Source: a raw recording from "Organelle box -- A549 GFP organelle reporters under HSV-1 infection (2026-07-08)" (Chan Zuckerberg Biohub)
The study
Live A549 human lung adenocarcinoma cells, each well carrying one GFP-tagged organelle marker, are filmed uninfected or infected with mCherry-tagged herpes simplex virus 1 (HSV-1) at MOI 3. The collection allows organelles, nuclei and viral signal to be followed over time.

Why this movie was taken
It is one field of an uninfected control well (A4), one of 18 control fields with this marker (32 are infected); it was not chosen for what it shows. Top left: GFP-PEX3, a peroxisome marker, as a maximum projection that may not span the cells' whole depth. Top right: label-free phase reconstructed from brightfield, one plane. Bottom left: the virus's mCherry channel, one plane; no virus was added here. Bottom right: Hoechst (DNA), one plane. Spinning-disk confocal, 0.351 µm per pixel. Seven frames, at 0, 3, 6, 9, 12, 15 and 18 h after virus was added to the infected wells. Cells can move, divide or detach unseen between frames. Fluorescence is shown with fixed contrast and gamma 0.7, and the brightest parts can saturate. Bleaching, drift and focus are not corrected.

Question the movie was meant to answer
Without virus, do the number, brightness and distribution of the GFP-PEX3 signal, the nuclei and the cells' appearance change over 18 h, and if so, how?

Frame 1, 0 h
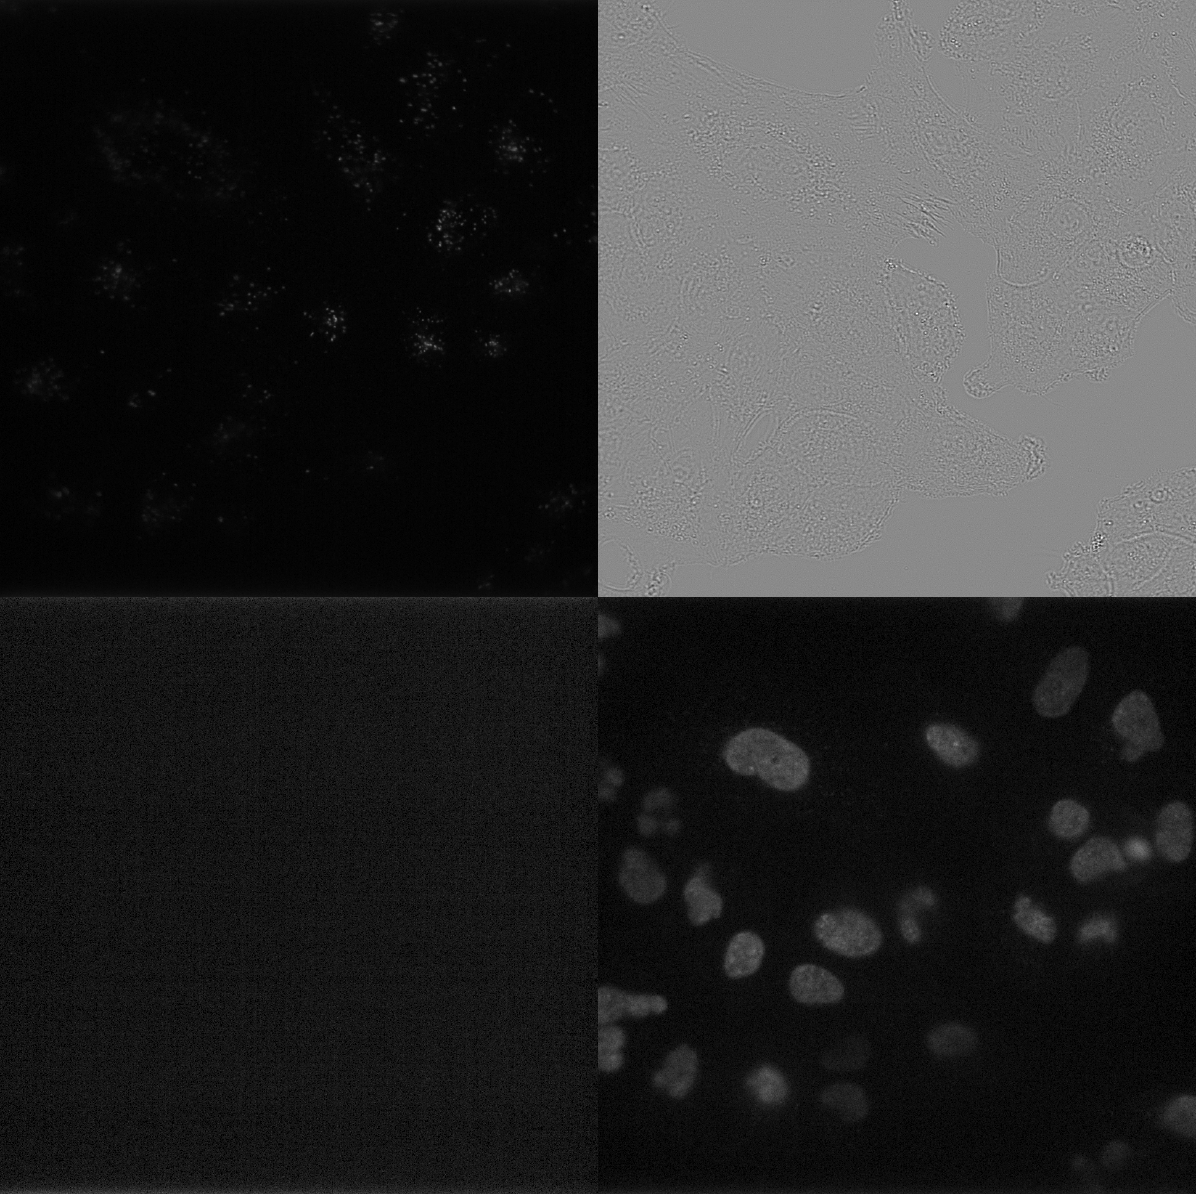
These A549 lung cancer cells carry GFP on PEX3, a peroxisomal membrane protein that docks PEX19 so that other membrane proteins can be inserted. Peroxisomes break down very-long-chain fatty acids, handle hydrogen peroxide, start making ether lipids and host some antiviral signalling through MAVS. Cells adjust their number by growth, division and pexophagy, and move them along microtubules. In other work, HSV-1 increases peroxisome numbers (PMC9366835), so this uninfected well tests what peroxisomes do over 18 h without virus.

At the start the cells are attached and well spread, forming a sheet with open gaps and ruffled or drawn-out free edges. Their peroxisomes appear as faint GFP-PEX3 puncta, mostly gathered near nuclei; the cell with the largest nucleus has a dimmer, wider scatter around it. This frame is out of focus in GFP, phase and Hoechst alike, so the faint signal, and the near-absence of puncta in some cells, says little about peroxisome content; reporter expression may also vary.

About thirty nuclei are visible. Many are smooth ovals, but several are lobed or split into pieces, probably from earlier faulty divisions, with apoptosis possible in some. Beside the central opening, one cell holds two DNA lobes joined by a faint arc. One small, bright nucleus lies in a rounded cell, which could be dying or dividing. The mCherry channel shows only background, so these irregular nuclei cannot be attributed to added virus.

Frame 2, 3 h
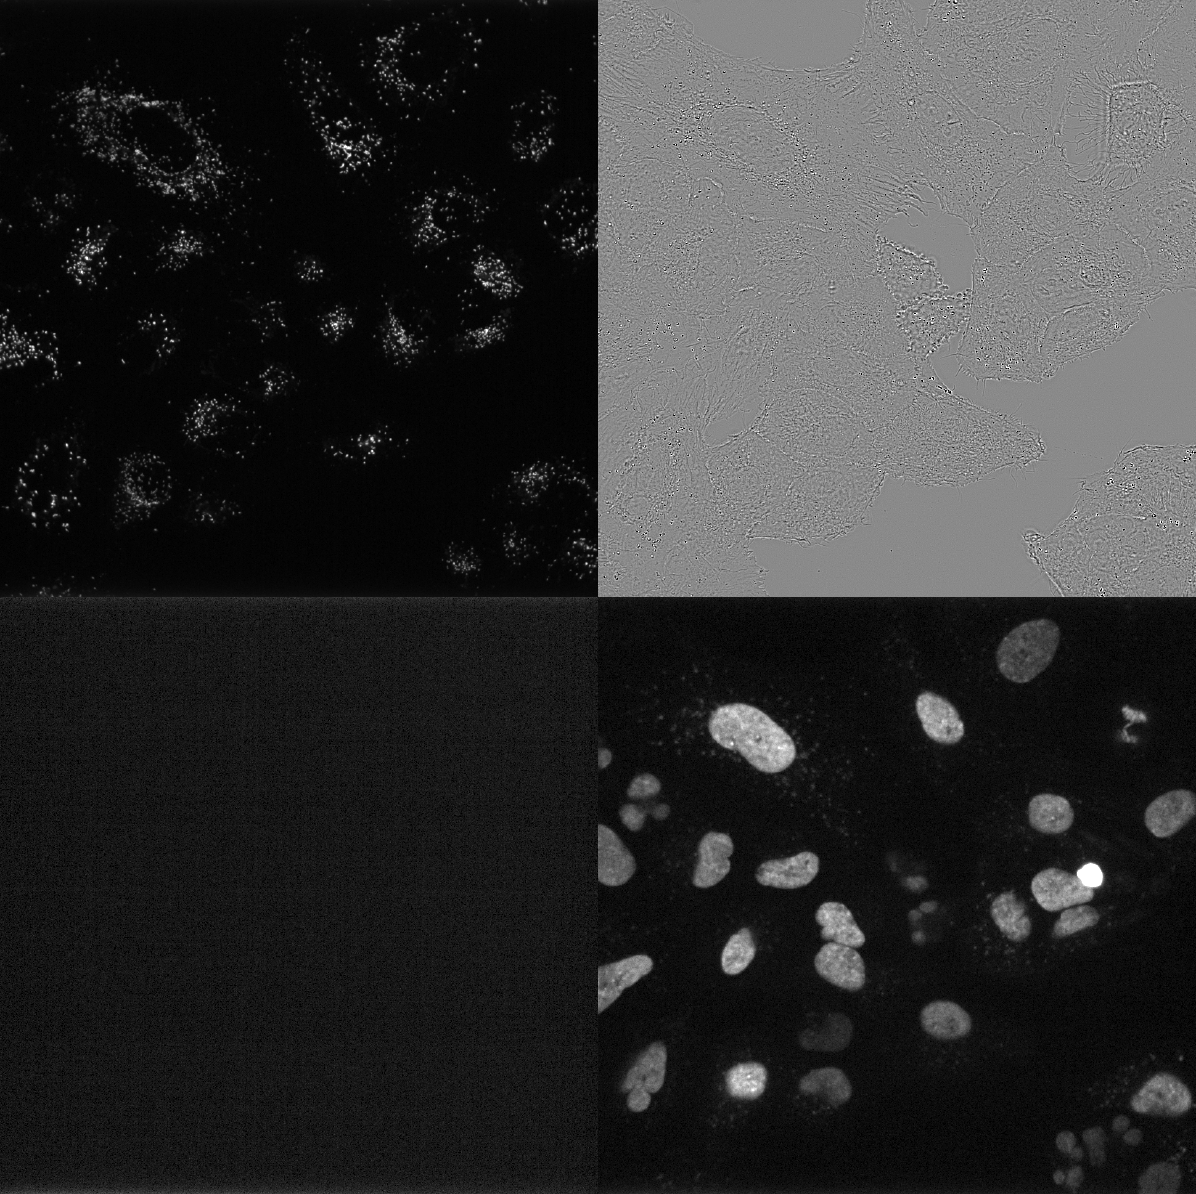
The cells remain attached, moving and dividing. Near the upper right, the cell with a lobed nucleus has contracted on retraction fibres and its DNA is now two condensed masses about 7 µm apart joined by a thin strand, probably anaphase with a chromatin bridge, an error in which sister chromatids fail to separate cleanly. Its peroxisomes lie unequally around the two masses. Beside the central opening, where one cell held a two-lobed nucleus, two cells with a border between them now each hold several small nuclear pieces, so that cell has probably just divided badly, although a neighbour moving in is possible.

GFP-PEX3 puncta look far brighter and more numerous, still mainly perinuclear, and ring the largest nucleus densely. Nuclei and phase detail sharpened at the same time, while other uninfected fields that were sharp at 0 h show no such jump, so better focus explains most of it rather than a burst of new peroxisomes.

The small bright nucleus is now intensely compact, favouring death over division. It moved along with the neighbouring nucleus, so the corpse may be attached or engulfed. One fragmented nucleus near the left edge persists without condensing. Faint Hoechst dots around several nuclei could be mitochondrial DNA or dye in lysosomes. The sheet's central opening has narrowed to a small gap, and mCherry stays at background.

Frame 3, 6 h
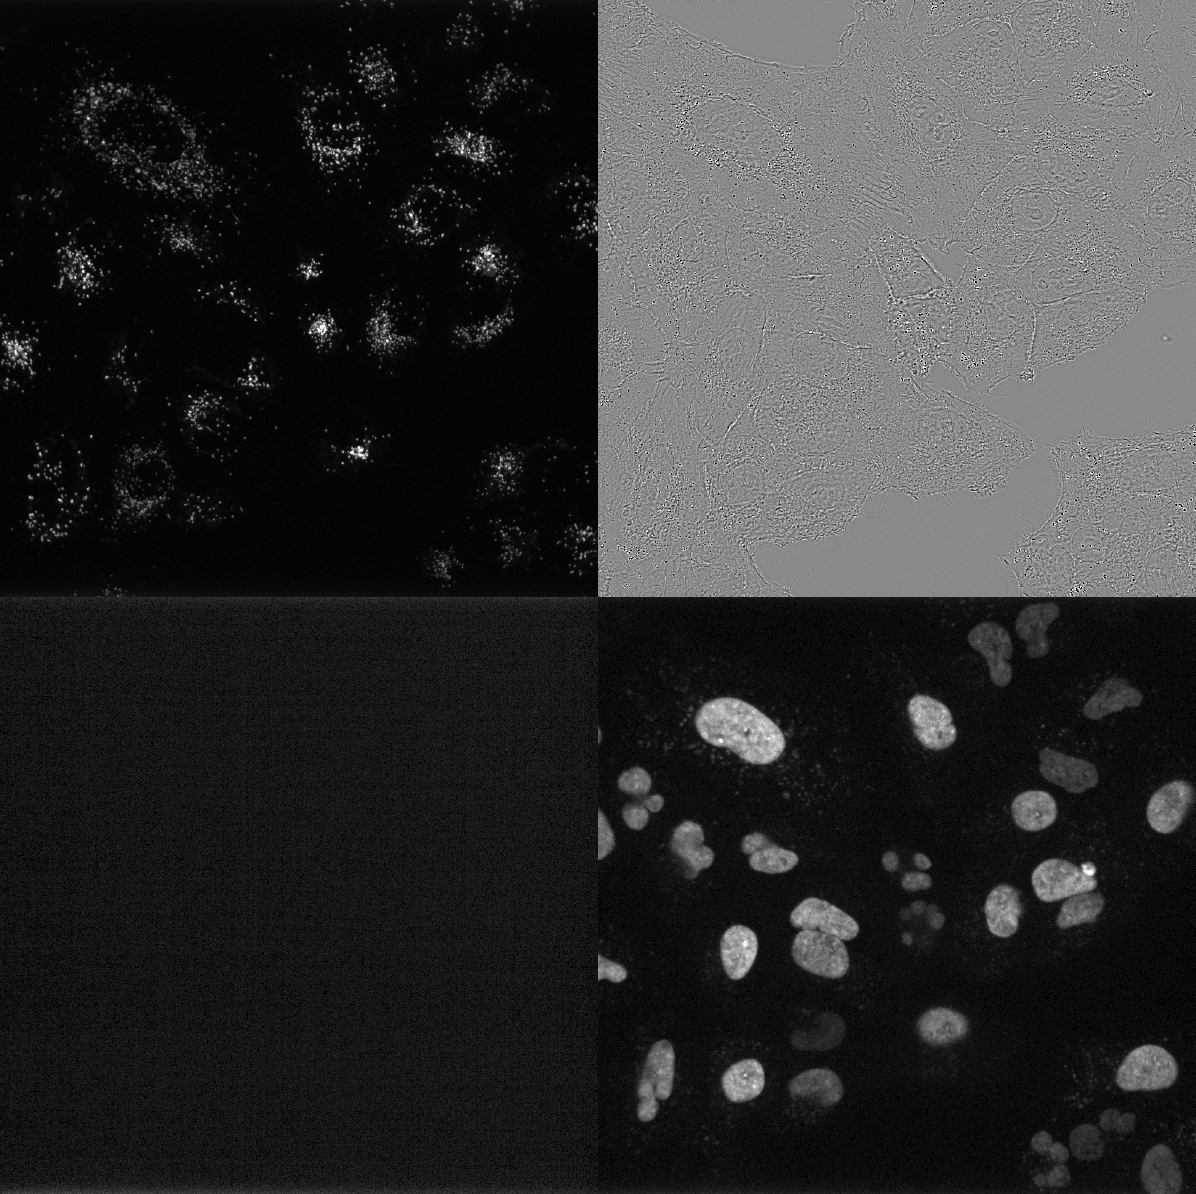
The A549 population is still dividing. The bridged anaphase cell has probably finished mitosis: two dim, irregular nuclei now flank its former position, and the cells around them are spread again, which argues against apoptosis. Just above, one large oval nucleus has been replaced by two similar lobed nuclei, probably a second division that began and ended between frames, although migration could contribute; together the pair carries nearly the Hoechst signal of the single nucleus before it. Each probable daughter has its own GFP-PEX3 cluster, as expected if the peroxisomes were shared out at division. Lobing in the bridged cell's daughters fits imperfect chromosome segregation, but nuclei still re-forming after mitosis would look similar.

The compact nucleus has shrunk to a small remnant still against its neighbour, consistent with digestion of an engulfed corpse, though partial detachment is possible.

Elsewhere, GFP-PEX3 stays near its 3 h brightness, so the earlier jump did not continue. Peroxisomes in a few cells draw into tighter juxtanuclear clusters, probably by transport along microtubules. Fragmented nuclei persist, the central gap nearly closes, and mCherry remains background.

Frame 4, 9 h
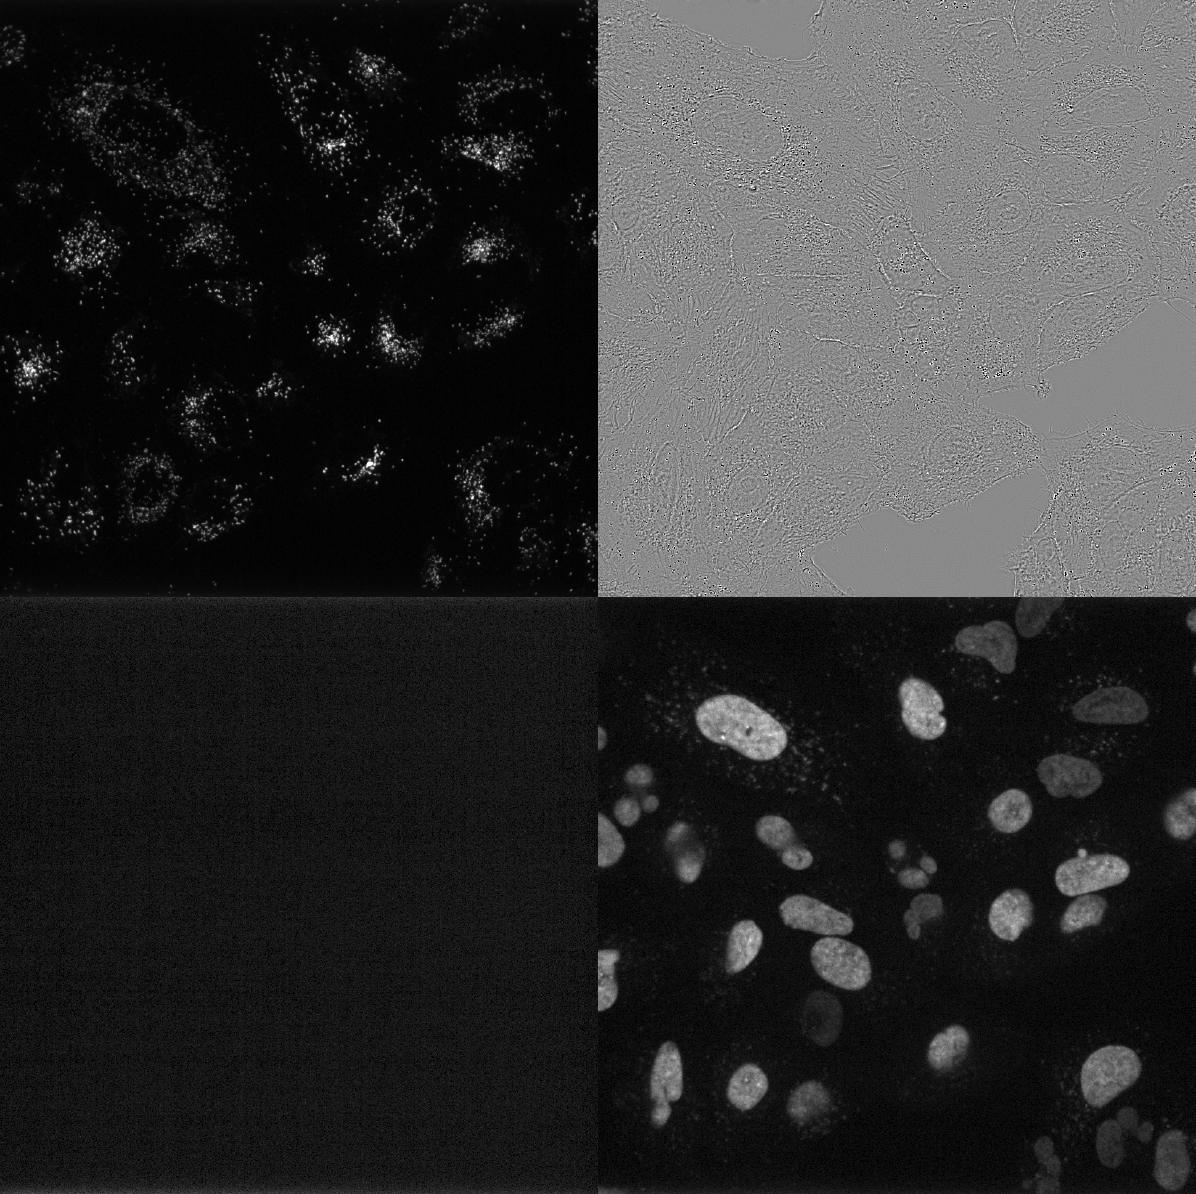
The probable daughter cells from the 3-6 h divisions are settling into interphase. Their nuclei have broadened, by roughly a fifth to three-fifths in area where they can be measured, while staying dim, as expected when chromatin decondenses and nuclei import protein and flatten in G1. The bridged cell's two daughters have become smooth ovals with no visible micronucleus, while one nucleus of the other pair stays notched. Around the upper-right daughter, GFP-PEX3 puncta now spread into a broad ring as the cell flattens.

In the lower-right group, a compact peroxisome cluster has opened into a wide arc around a nucleus that has grown from about 210 to 310 µm² since 3 h, as a cell preparing for division might. Motor-driven transport during growth and spreading probably explains the arc better than a burst of new peroxisomes, since overall GFP-PEX3 brightness is little changed.

The corpse remnant is now a small, dimmer dot, supporting continued digestion. Of the two central many-piece cells, one has gathered its fragments into a single lobed nucleus, probably by fusion or re-expansion, though rotation through the single plane could do this; the other keeps separate pieces. The sheet's central gap has closed, and its lower gap is shrinking. No mitotic figures or new deaths are evident, and mCherry remains background.

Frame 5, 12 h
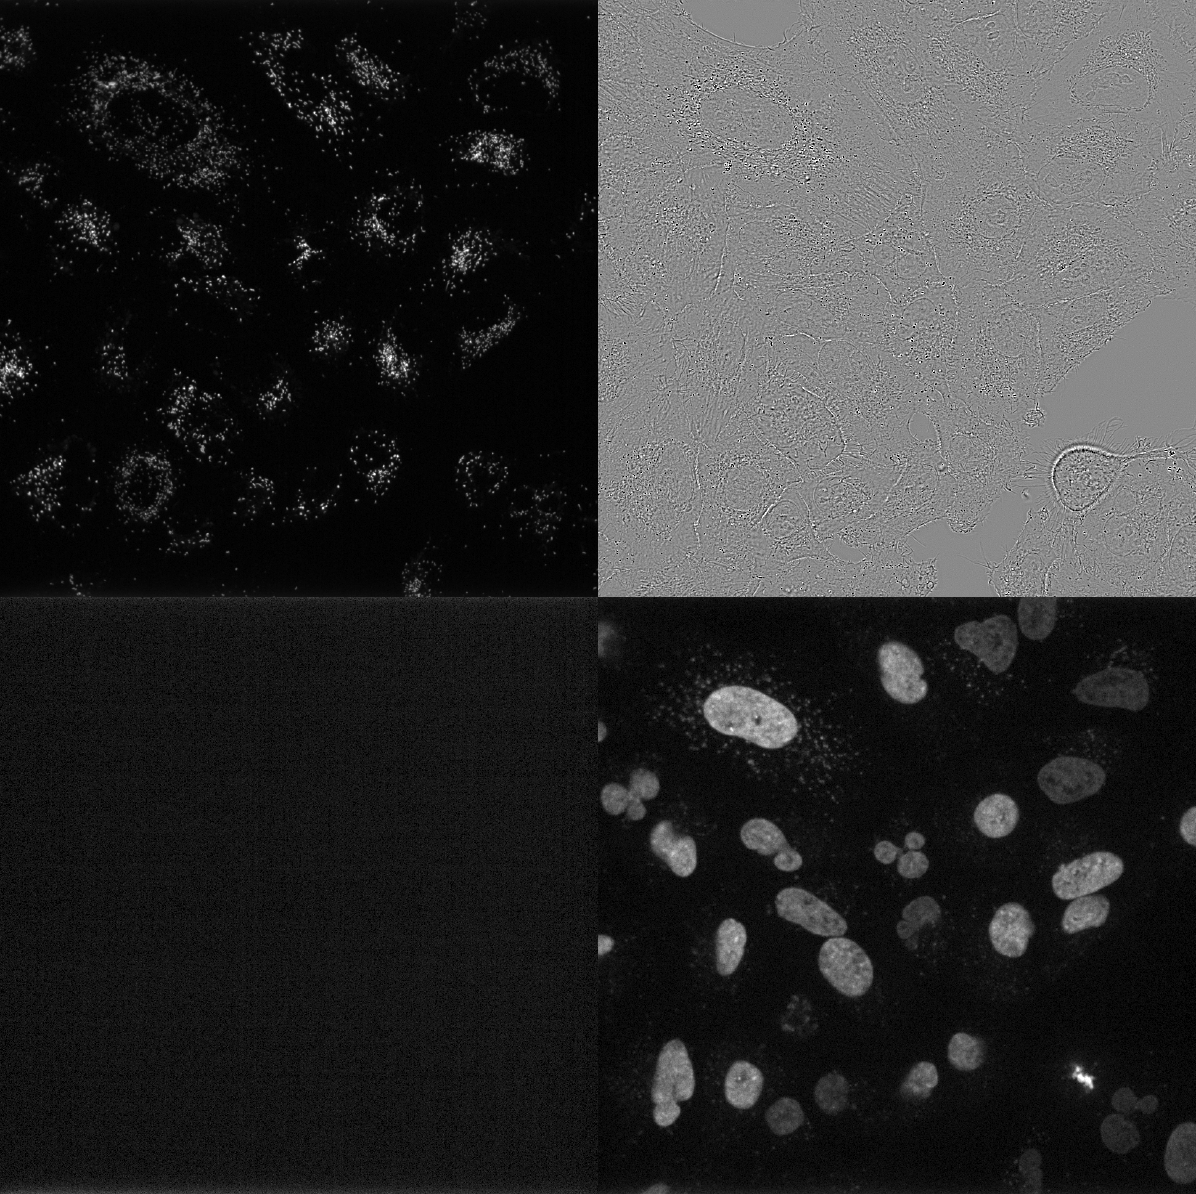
Four cells in the lower half of the sheet have been through, or are in, division. In the lower-right group, the cell with the enlarged nucleus has rounded up on thin retraction fibres, and its DNA is a compact, irregular, very bright plate, indicating prometaphase or metaphase with some chromosomes perhaps still unaligned. Its peroxisome arc has become a loose ring of separate puncta, as expected when interphase microtubules give way to a spindle; it shows no pair of polar clusters like those reported in dividing HeLa cells (PMC2633614). The 9 h arc may therefore partly have reflected growth before mitosis, rather than spreading alone.

Nearer the sheet's lower edge, two single nuclei have each been replaced by a pair of smaller ones, probably by divisions completed between frames: each pair together carries about the Hoechst signal of its single predecessor. Peroxisome signal accompanies both members of each pair, supporting partition between daughters.

One dim nucleus has broken up into separate clumps of chromatin, mostly around its rim, in a well-outlined cell whose peroxisomes have loosened across the cytoplasm. This is probably prophase; chromatin breakdown in a dying cell is less likely because the nucleus has not shrunk to a compact mass.

The corpse remnant is no longer distinct, and cells have nearly filled the lower gap. GFP-PEX3 brightness is broadly stable; mCherry stays at background.

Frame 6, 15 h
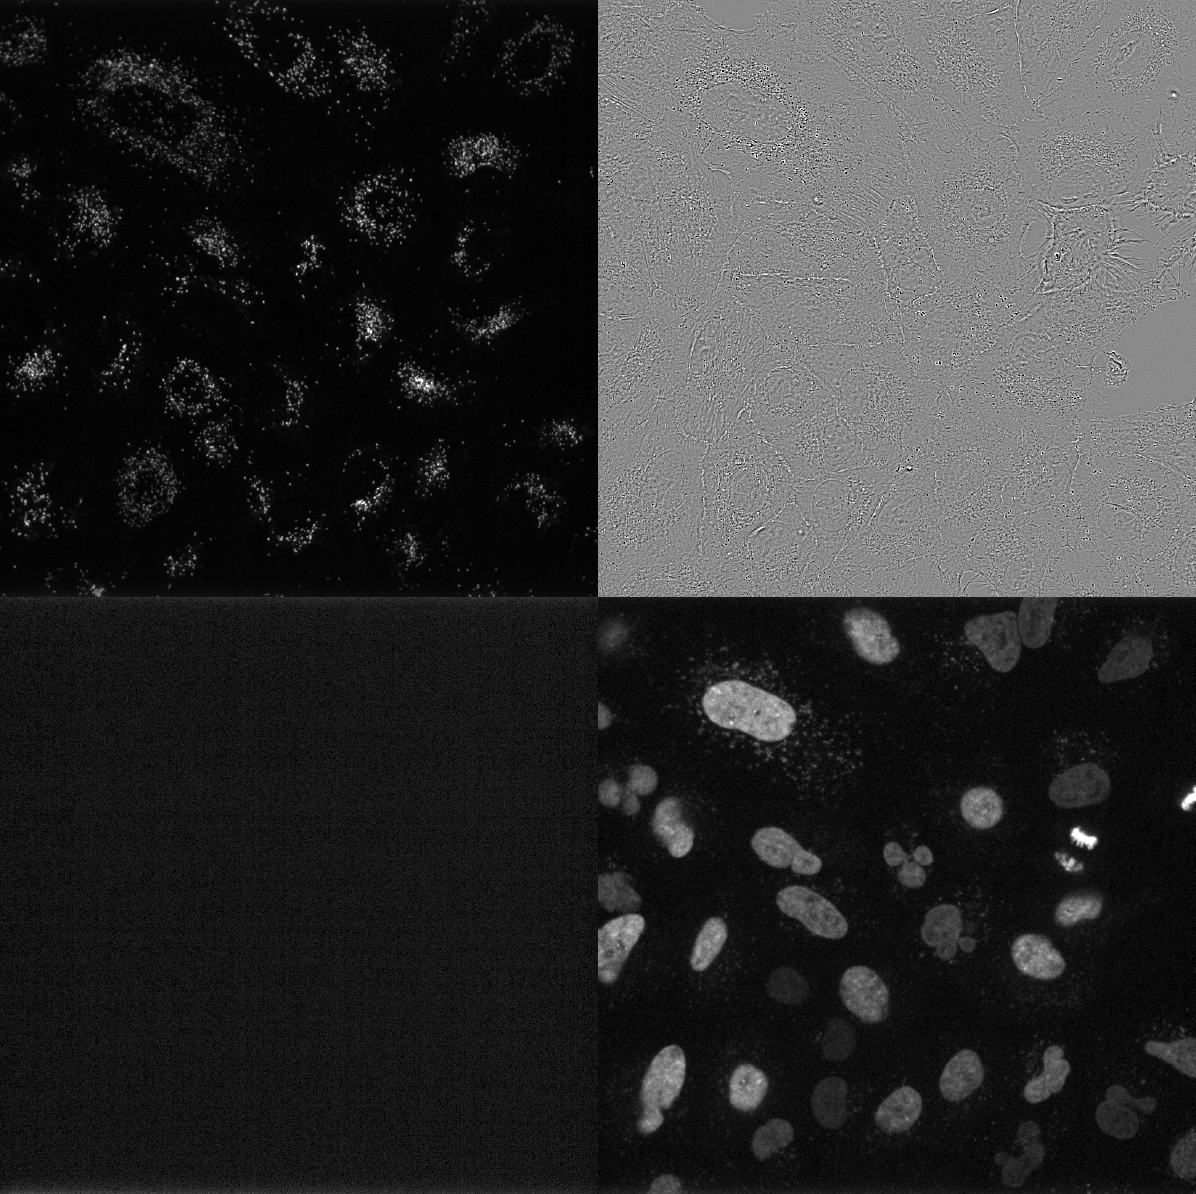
The A549 cells are still cycling, and two more are caught in mitosis. Near the right-hand gap, one of two neighbouring nuclei, the one the corpse remnant had lain against, has given way to two facing chromosome sets about 10 µm apart, with arms trailing toward each other, in a contracted cell held by retraction fibres. This is anaphase; the second set is dimmer, probably because the spindle is tilted out of the plane. Taking up a corpse, if this cell did so, did not stop it dividing. Its compact GFP-PEX3 cluster has become a sparse arc beside the two sets, repeating the mitotic scattering seen at 12 h. A second contracted cell at the field's edge also has condensed DNA.

The 12 h mitotic cell has respread and probably divided: two separated, irregular nuclei now lie nearby, each with peroxisomes. The clumped dim nucleus has been replaced by two smooth, dim ones flanked by two GFP-PEX3 clusters, with about the same summed Hoechst signal as the single nucleus at 9 h, as expected after prophase and division. The lower-edge daughters' nuclei have enlarged.

Cells have closed the lower gap and narrowed the right one. Overall GFP-PEX3 brightness holds, and mCherry stays at background.

